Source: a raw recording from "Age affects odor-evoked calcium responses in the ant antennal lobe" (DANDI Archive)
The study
The authors image the antennal lobe of living clonal raider ants (Ooceraea biroi) by volumetric two-photon microscopy to ask whether odour coding differs between young, nurse-like ants (about two weeks old) and older, forager-like ants (about two months). Ants receive five general odorants, two alarm pheromones or paraffin oil solvent; odours are at 3% or 48%.

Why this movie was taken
It is one recording of many, not chosen for what it shows and possibly uneventful. A 16-day-old worker (clonal line B; ie1-DsRed, ObirOrco-QF2, 15xQUAS-GCaMP6s) is given 48% ethanol, triggered from 2.4 to 7.4 s. GCaMP6s reports calcium in Orco-positive olfactory sensory axons in the glomeruli. Right lobe; lateral up, anterior right, per the caption. Top row: mean of 4 planes 25-70 µm deep; bottom: 4 planes 85-130 µm. Left: fluorescence, contrast set per row. Right: dF/F against the first 3 volumes (dark grey none, brighter a rise, black a fall). 40 volumes, 1.21 s apart, 0-47.18 s; 0.385 µm pixels. Only 8 of 33 planes are used, so glomeruli elsewhere are missed. Aligned in x and y only: depth shifts can give flicker or mottling, and bleaching slow dimming.

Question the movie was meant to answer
Does calcium in the glomeruli change around the ethanol stimulus, and if so where, when and for how long?

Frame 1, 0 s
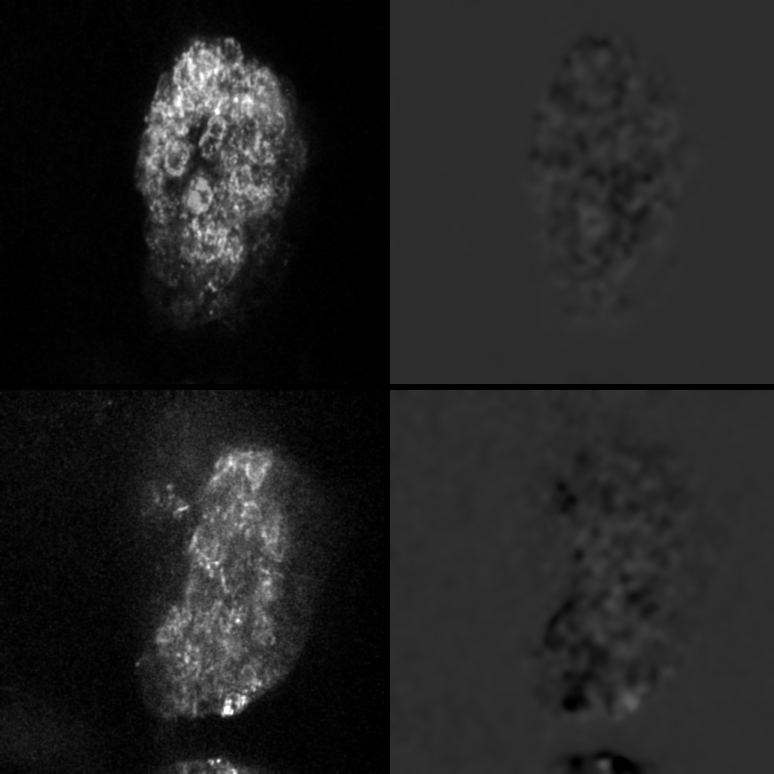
The ant's antennal lobe is the first relay for smell. Sensory neurons in the antenna send axons into it, and in insects generally, neurons sharing a receptor converge on the same glomerulus, where they synapse onto projection neurons and local interneurons. Clonal raider ants have about 500 glomeruli, reflecting a greatly expanded odorant receptor family. Odorant opens receptor-Orco channels in the antenna, spikes travel down the axons, and calcium enters their terminals. GCaMP6s here reports that presynaptic input, not the lobe's output, so ethanol should show which receptor channels it recruits.

The stimulus is still 2.4 s away, and the lobe is at rest. Resting GCaMP6s already outlines the packed neuropil: several glomeruli in the superficial slab have bright rims around darker cores, consistent with Orco axons ending mainly near the glomerular edge, while one neighbour is filled more evenly. The deeper slab shows less distinct glomeruli and a few intense spots at its medial margin. No glomerulus stands out as active in dF/F, which is expected because this volume is part of its own baseline. The fine mottling is mostly noise, and the paired dark and light patches at the deep medial edge probably reflect slight tissue movement rather than calcium.

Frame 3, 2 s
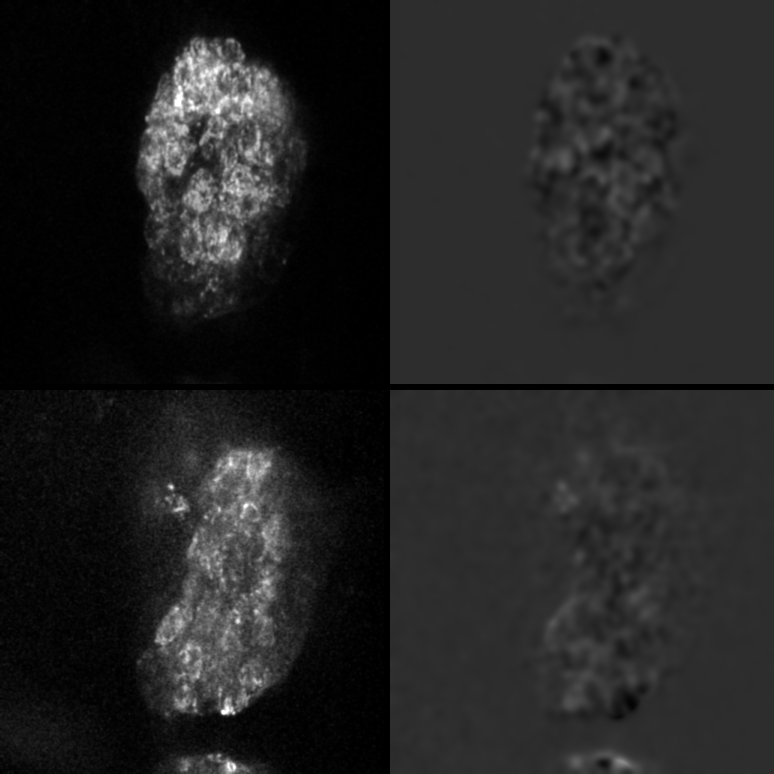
The sensory axons show no recognisable odour response yet. The ethanol trigger falls at about the time of this volume, and the vapour still has to reach the antenna and diffuse into the sensilla before receptors can open.

What changed is more likely the depth at which the glomeruli are sampled. Between 1 and 2 s, the sharply ringed glomeruli of the superficial slab lose their clear outlines together, and the evenly filled one becomes mottled. A calcium rise in Orco axons should brighten a glomerulus without redrawing its outline. The ant's brain probably moved slightly, from breathing, haemolymph pumping or muscle action. The deep posterior-medial edge has gone from dark to light in dF/F and the anterior-medial patch from light to dark; this reversal fits such drift, and is partly forced by these volumes being their own baseline. The filled look noted at 0 s may therefore reflect where that glomerulus was cut, not a different axon arrangement.

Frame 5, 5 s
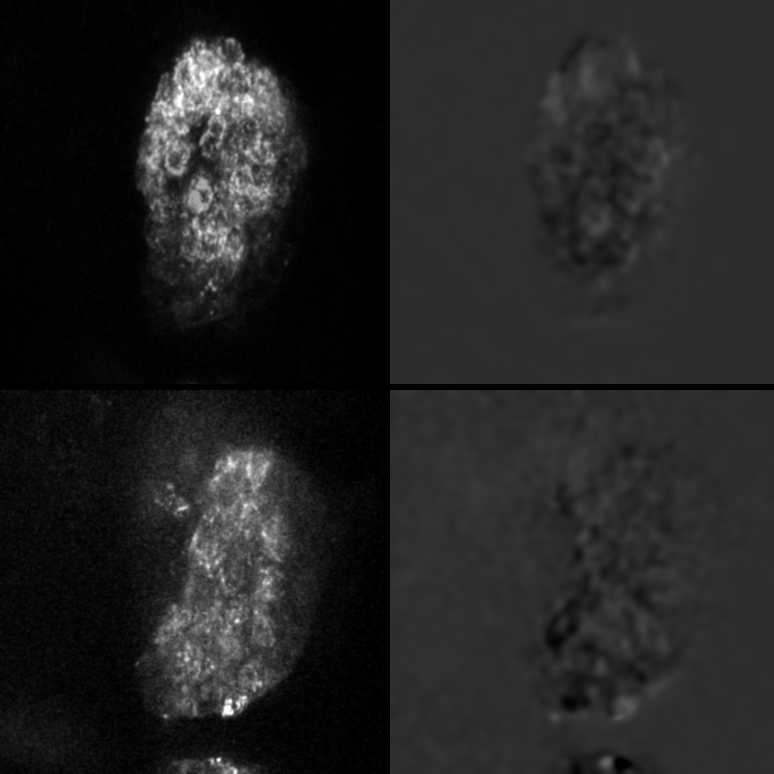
About 2.4 s into the ethanol trigger, Orco axons at the superficial margin of the lobe give the first weak sign of a calcium rise. At 4 s these terminals are still near baseline; by 5 s the lateral, posterior-lateral and anterior glomeruli are about 8-11% above it, while the centre is flat or slightly lower. This could be a weak, broad input just arriving, but it would have to persist in place to count as a response, because the brain moves in the same volume.

The superficial glomeruli have regained their sharp rims and the evenly filled one is solid again, so the brain has probably moved back toward its earlier depth. That supports reading the filled look as a matter of where the glomerulus is cut. In the deep slab, where terminals show no overall rise, a ringed glomerulus at the posterior-medial edge loses its outline and turns dark in dF/F, while the medial margin next to it shows dark and light patches. Ethanol could in principle silence tonically firing sensory neurons, but that should dim the glomerulus without erasing its shape, so displacement fits better.

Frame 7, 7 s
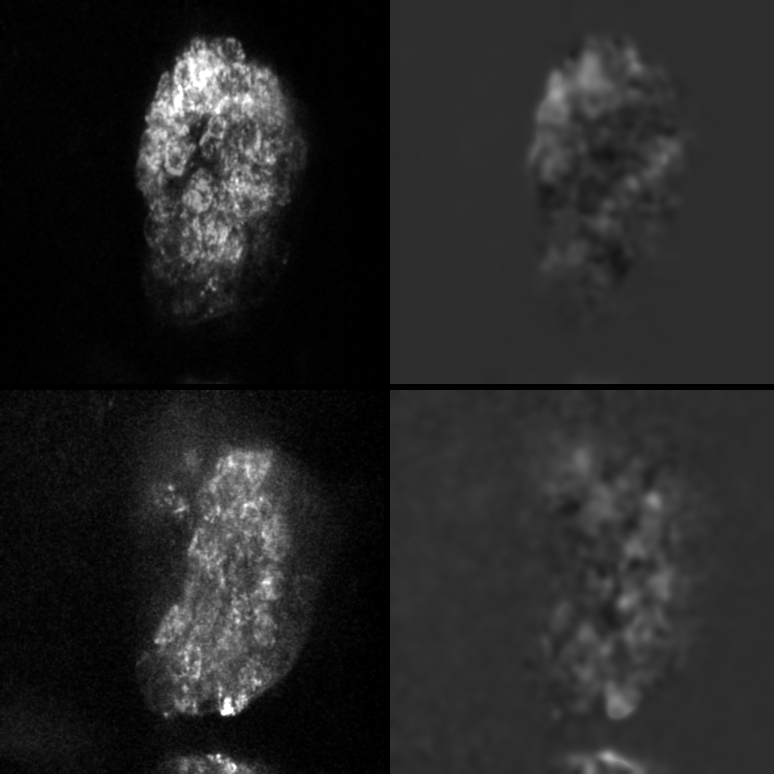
Orco axons now respond to ethanol, with calcium rising first in a regional subset of superficial glomeruli and then, more weakly, in the deep slab. By 6 s the lateral and posterior-lateral superficial glomeruli are about 25-30% above baseline, with a smaller rise anteriorly, while the centre stays flat. The ringed glomeruli keep their outlines from 5 to 6 s, so displacement is a poor explanation, and the rise persists in place at 7 s. The faint lightening at 5 s was therefore probably its onset. A start about 1.2-2.4 s after the trigger probably reflects mostly vapour travel, plus some GCaMP6s lag.

Deep terminals are near baseline on average at 6 s and about 11% above it by 7 s, in scattered patches through the anterior half and medial third. The evenly filled glomerulus turns mottled again, so a depth shift may colour this pattern, but the earlier shifts changed the deep average by only about 3%. A diffuse lateral-posterior deep spot lies below the responding superficial glomeruli and could be their out-of-focus light. The medial-edge patch sits among very bright puncta and was also light at 0 and 5 s, so movement explains it better than ethanol.

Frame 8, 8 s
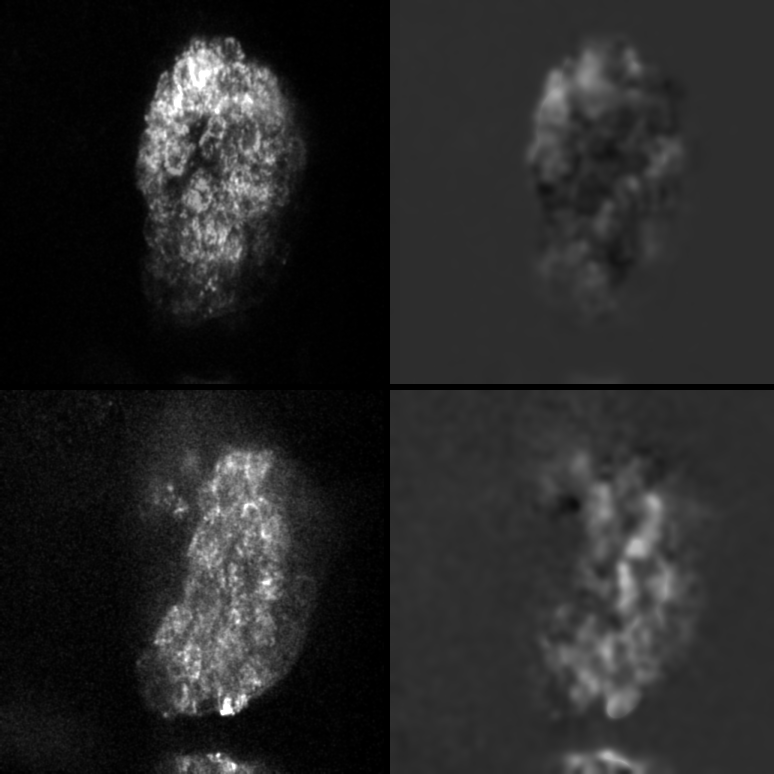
Calcium now rises across most of the deep Orco terminals, about 1 s after the ethanol trigger ends, while the superficial response holds. The deep slab averages about 21% above baseline, roughly twice its 7 s level. The rise is strongest along the anterior half in two elongated patches, with a third toward the lateral end and a more diffuse gain across the medial third. Trigger closure at 7.4 s need not stop input at once: residual vapour can keep receptors open, and GCaMP6s reports calcium with a slow decay. The later deep rise may mean that those channels are less sensitive or are reached more slowly, which this movie cannot separate.

Movement probably shapes some of the detail. A curved glomerular rim near the lateral end sharpens, and the beaded spots outside the posterior-lateral border now adjoin a darker dF/F patch, so the narrow strips could partly be rims moving into view. However, almost no deep tissue dims in exchange, so displacement alone explains the broad gain poorly. The superficial lateral and posterior-lateral glomeruli stay about 30-40% above baseline around a flat or darker centre, making them the firmest responders. The dim medial end of that slab now begins to rise too.

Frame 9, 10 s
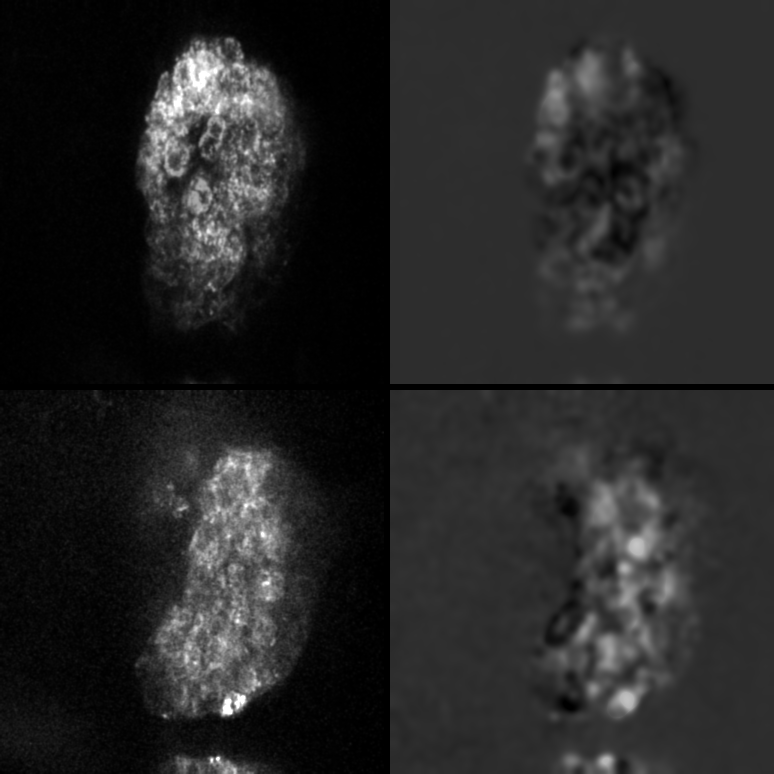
Calcium stays raised in both superficial and deep Orco terminals about 2 s after the ethanol trigger closes, although the superficial response is past its peak. The superficial lateral and posterior-lateral glomeruli keep about 27-32% above baseline, while the anterior superficial patch weakens and the medial end climbs to about 20%. Persistence here could be lingering vapour, continued firing or GCaMP6s decay, and one volume cannot separate them.

The brain has also shifted in depth again. The superficial ringed glomeruli regain crisp rims, dark dF/F rings appear in the centre of that slab, and a dark oval returns at the deep posterior-medial edge, as at 5 s. Ring-shaped losses fit displaced rims better than silenced neurons. Deep down, the long anterior strips break into rounder spots and the curved lateral rim fades, so displacement probably shaped much of the strip pattern at 8 s. Yet the deep slab still averages about 18% above baseline, whereas at the similar-looking depth at 5 s it was slightly below. The broad deep rise is therefore probably calcium. The compact anterior spot stays in place and brightens, but the medial-edge patch brightens as this depth returns, so it is more likely bright puncta moving.

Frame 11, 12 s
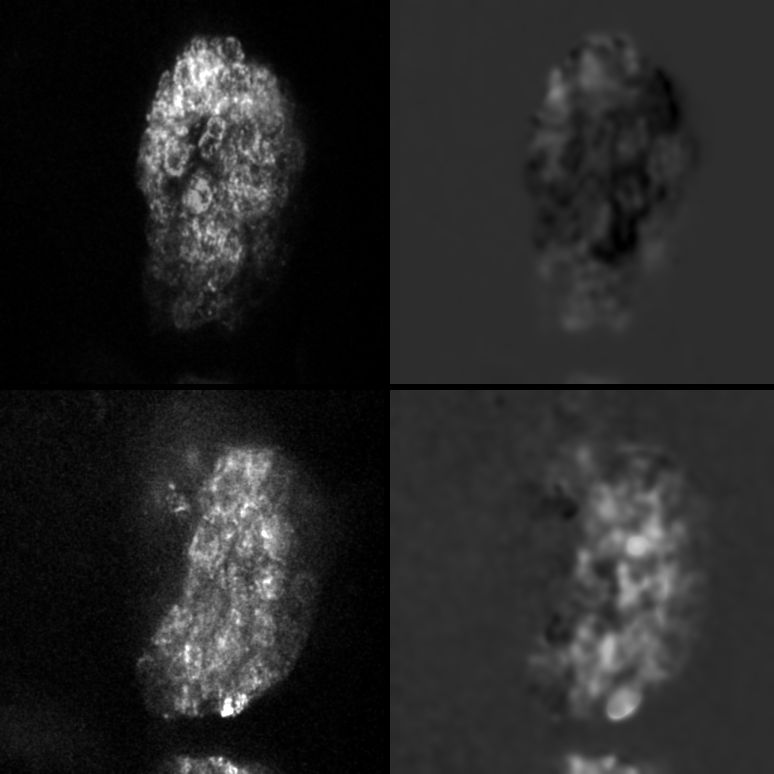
Calcium in the superficial Orco terminals is now falling back, while the deep signal reaches its highest level so far, about 4.7 s after the ethanol trigger closes. The lateral and posterior-lateral glomeruli still hold about 22-27% above baseline at 11 s, then drop to about 15-18% by 12 s. Sensory firing there is probably subsiding as vapour clears, with terminals extruding and buffering calcium. The deep slab instead rises from about 21% to 26% above baseline, so the two groups of terminals follow different time courses.

Displacement may exaggerate this contrast. By 12 s the superficial anterior-lateral border darkens in dF/F, the deep posterior-medial dark oval loses its ring, and a faint ringed glomerulus appears at the deep anterior margin, so the brain has probably shifted again. However, the main superficial rings stay sharp, so some of the decline is probably real.

The compact deep anterior spot stays at more than twice its baseline, strengthening its case as a responder. The medial-edge patch now fills a smooth oval of glomerular size, but tissue beyond that edge brightens too, so movement probably contributes. Slower odour clearance or sustained firing could explain a lasting deep response, but this interval cannot tell them apart.

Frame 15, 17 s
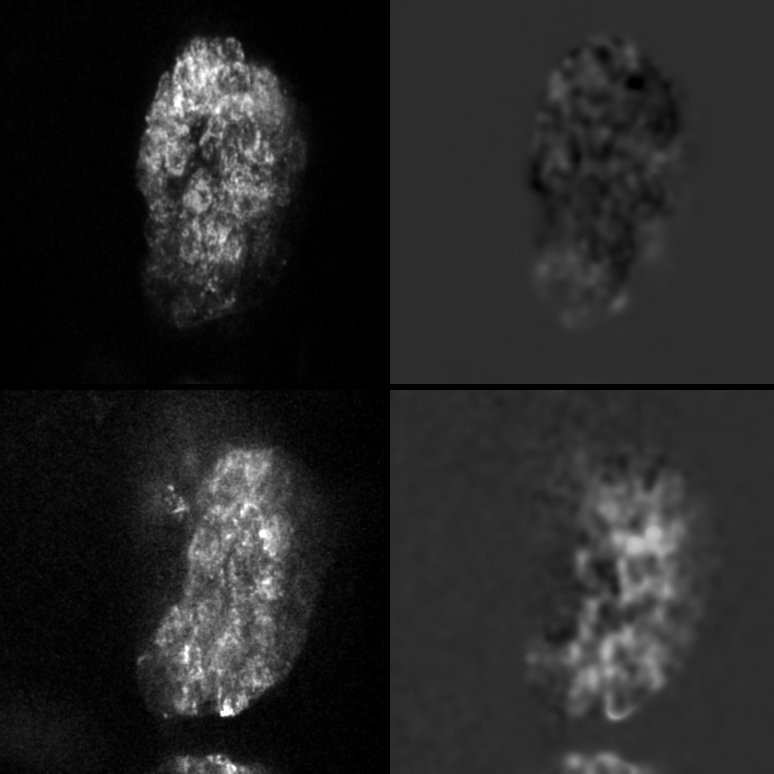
Calcium in the superficial Orco terminals decays gradually while the deep terminals stay strongly raised, about 9.5 s after the ethanol trigger closes. The posterior-lateral superficial glomeruli fall from about 17% above baseline at 13 s to 7% at 17 s, and the lateral ones from about 13% to 4%. The medial end of that slab stays near 20%, a slower course resembling the deep slab's. The rest lies slightly below baseline, which could be bleaching, displacement or reduced tonic firing.

The deep slab averages about 20-26% above baseline throughout, highest near 16 s. A second spot beside the compact anterior one, already raised at 8 s, stands out by 13 s, and both persist to 17 s. They hold even as the superficial rings blur between 16 and 17 s, so that shift does not explain them. GCaMP6s decay alone would probably not last this long; residual vapour or continued firing could. In Drosophila, sensory axon terminals can likewise keep raised calcium after an odour ends (PMC5960692). A depth offset may add to the deep pattern, but it would not readily give a rise this broad.

The medial-edge oval shrinks from 13 s and is only a curved outline by 16-17 s, so a tissue boundary moving through the slab fits it better than calcium decay.

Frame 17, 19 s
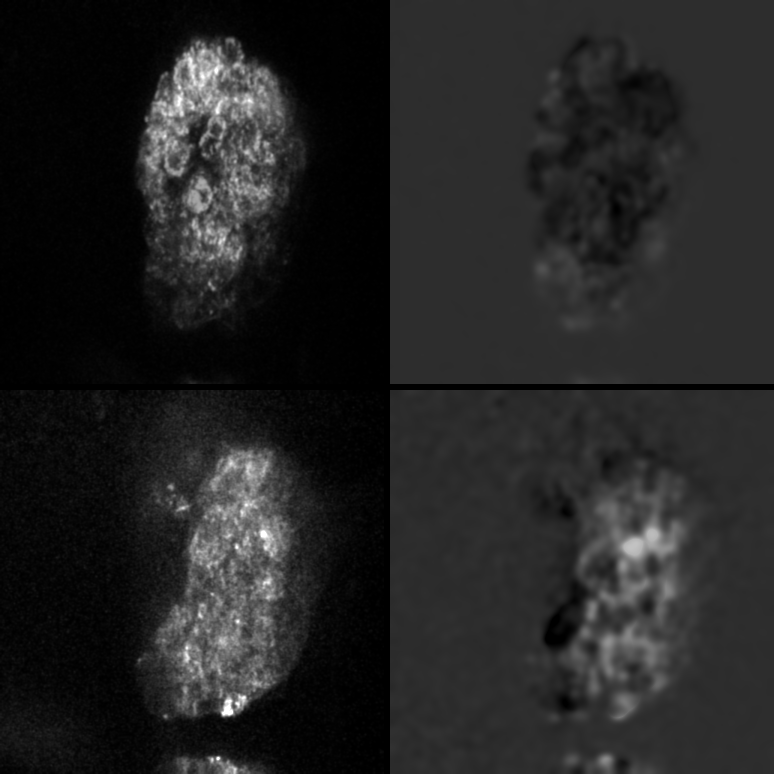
The deep Orco terminals begin to lose calcium about 12 s after the ethanol trigger closes, and the superficial ones show no renewed rise. The deep average drops from about 24% above baseline at 17 s to 19% at 18 s and 13% at 19 s. The lateral and posterior-lateral superficial glomeruli have reached baseline by about 18 s, and most of that slab lies slightly below it; only the medial end stays lighter. Bleaching, displacement or less tonic firing could all cause this broad superficial dimming.

Part of the deep drop comes with movement: by 19 s the superficial glomeruli regain crisp rims, and a black oval returns at the deep posterior edge. Its recurrence with the sharp rims, as at 5 and 10 s, favours a glomerulus leaving the slab over silenced neurons. The curved medial outline also breaks up, as a shifting boundary would.

The two compact deep anterior spots survive this shift nearly unchanged, though no such rise was convincing at the similar-looking depth at 5 s. Back-and-forth motion alone therefore explains them poorly. One sits on a very bright punctum, so a bright structure carried in by slow drift could still inflate it.

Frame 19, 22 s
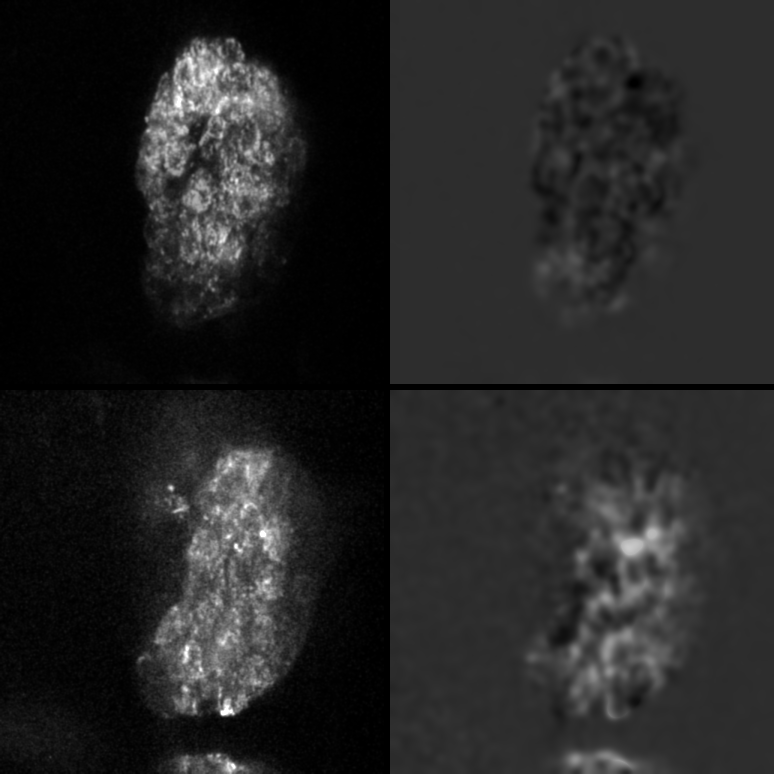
The sensory axons show no new odour response about 14.5 s after the ethanol trigger closes, and the deep terminals hold a reduced calcium signal. The deep slab averages about 16-17% above baseline at 21-22 s, down from about 24% at 17 s. Superficial terminals stay at or slightly below baseline, apart from the lighter medial end, so the earlier lateral response has not returned.

The lobe barely changes until 21 s, then the brain probably shifts depth again. By 22 s the superficial rims blur, the deep black posterior oval shrinks and fades, and the beaded spots outside the posterior-lateral border go from dark to faintly light. Such coordinated changes fit glomeruli moving back into the slab better than sensory neurons resuming firing. The brighter arc beyond the medial edge probably has the same cause.

The two compact deep anterior spots persist through this move too, although the one on the bright punctum weakens slightly as that punctum shrinks. Small puncta also stand out more sharply beneath the larger spot, so bright structures drifting in may inflate both. The surrounding mesh changes far less with this move than it rose after ethanol, so it is probably still mostly calcium.

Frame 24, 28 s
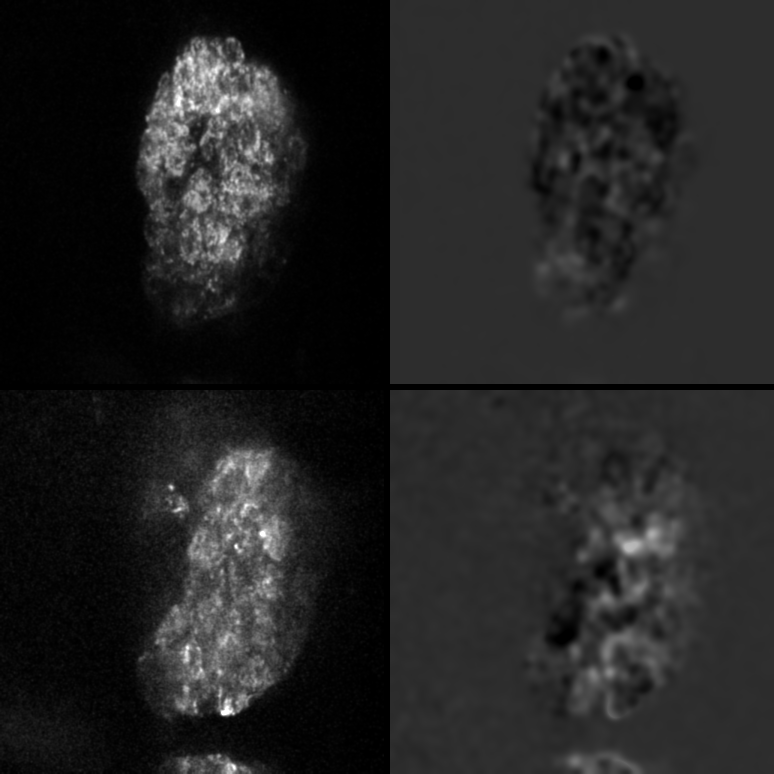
The calcium signal in the deep Orco terminals keeps ebbing about 20 s after the ethanol trigger closes, and no glomerulus shows a new response. The deep average falls from about 17% above baseline at 22 s to 7% at 28 s. The fading is gradual and uneven: the mesh at the lateral end thins from 22 to 25 s and is near or below baseline by 28 s, while the posterior margin darkens into a continuous strip. The superficial terminals lose only about 3% over the same time, so bleaching explains little of it. Falling calcium is the likelier main cause, as vapour clears or firing stops, with depth drift adding to the unevenness.

The brain also moves again: superficial rims sharpen at 25 s with a rounded black deep posterior oval, then blur by 27-28 s. This time the oval stays black as the rims blur, so back-and-forth motion no longer accounts for all of it; a lasting offset or deformation there probably adds to it.

The two compact deep anterior spots persist but weaken, and by 28 s the one on the bright punctum blends into a broader raised patch. That slow loss, in step with the surrounding mesh, fits calcium decay better than drift alone.

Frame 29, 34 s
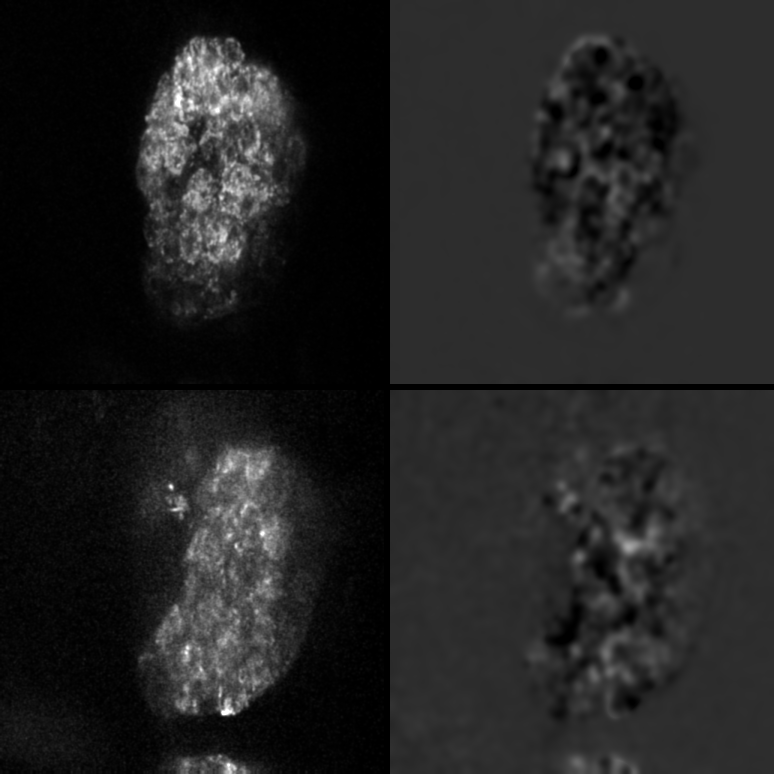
The deep Orco terminals return to baseline on average about 26.5 s after the ethanol trigger closes, and no glomerulus shows a new odour response. The deep average falls from about 6% above baseline at 29 s to near zero by 33-34 s. The two compact anterior spots are still clear at 29 s, then dim; by 34 s the one on the bright punctum is a faint remnant. Movement accompanies the loss: the superficial mottling strengthens, one glomerulus gains a light core inside a dark rim, the black deep posterior oval shrinks, and the beaded spots outside the posterior-lateral border turn light.

The 29 s volume is informative. The superficial slab is then almost evenly slightly below baseline, so it probably lies near its baseline depth, and what remains is more likely bleaching or reduced tonic calcium. The deep spots and the oval nevertheless persist, so one rigid depth offset explains them less well. The deep glomeruli otherwise keep much the same arrangement as they dim, which favours slow calcium decay for the broad signal and the spots. Uneven deformation of the lobe remains the better explanation for the oval.

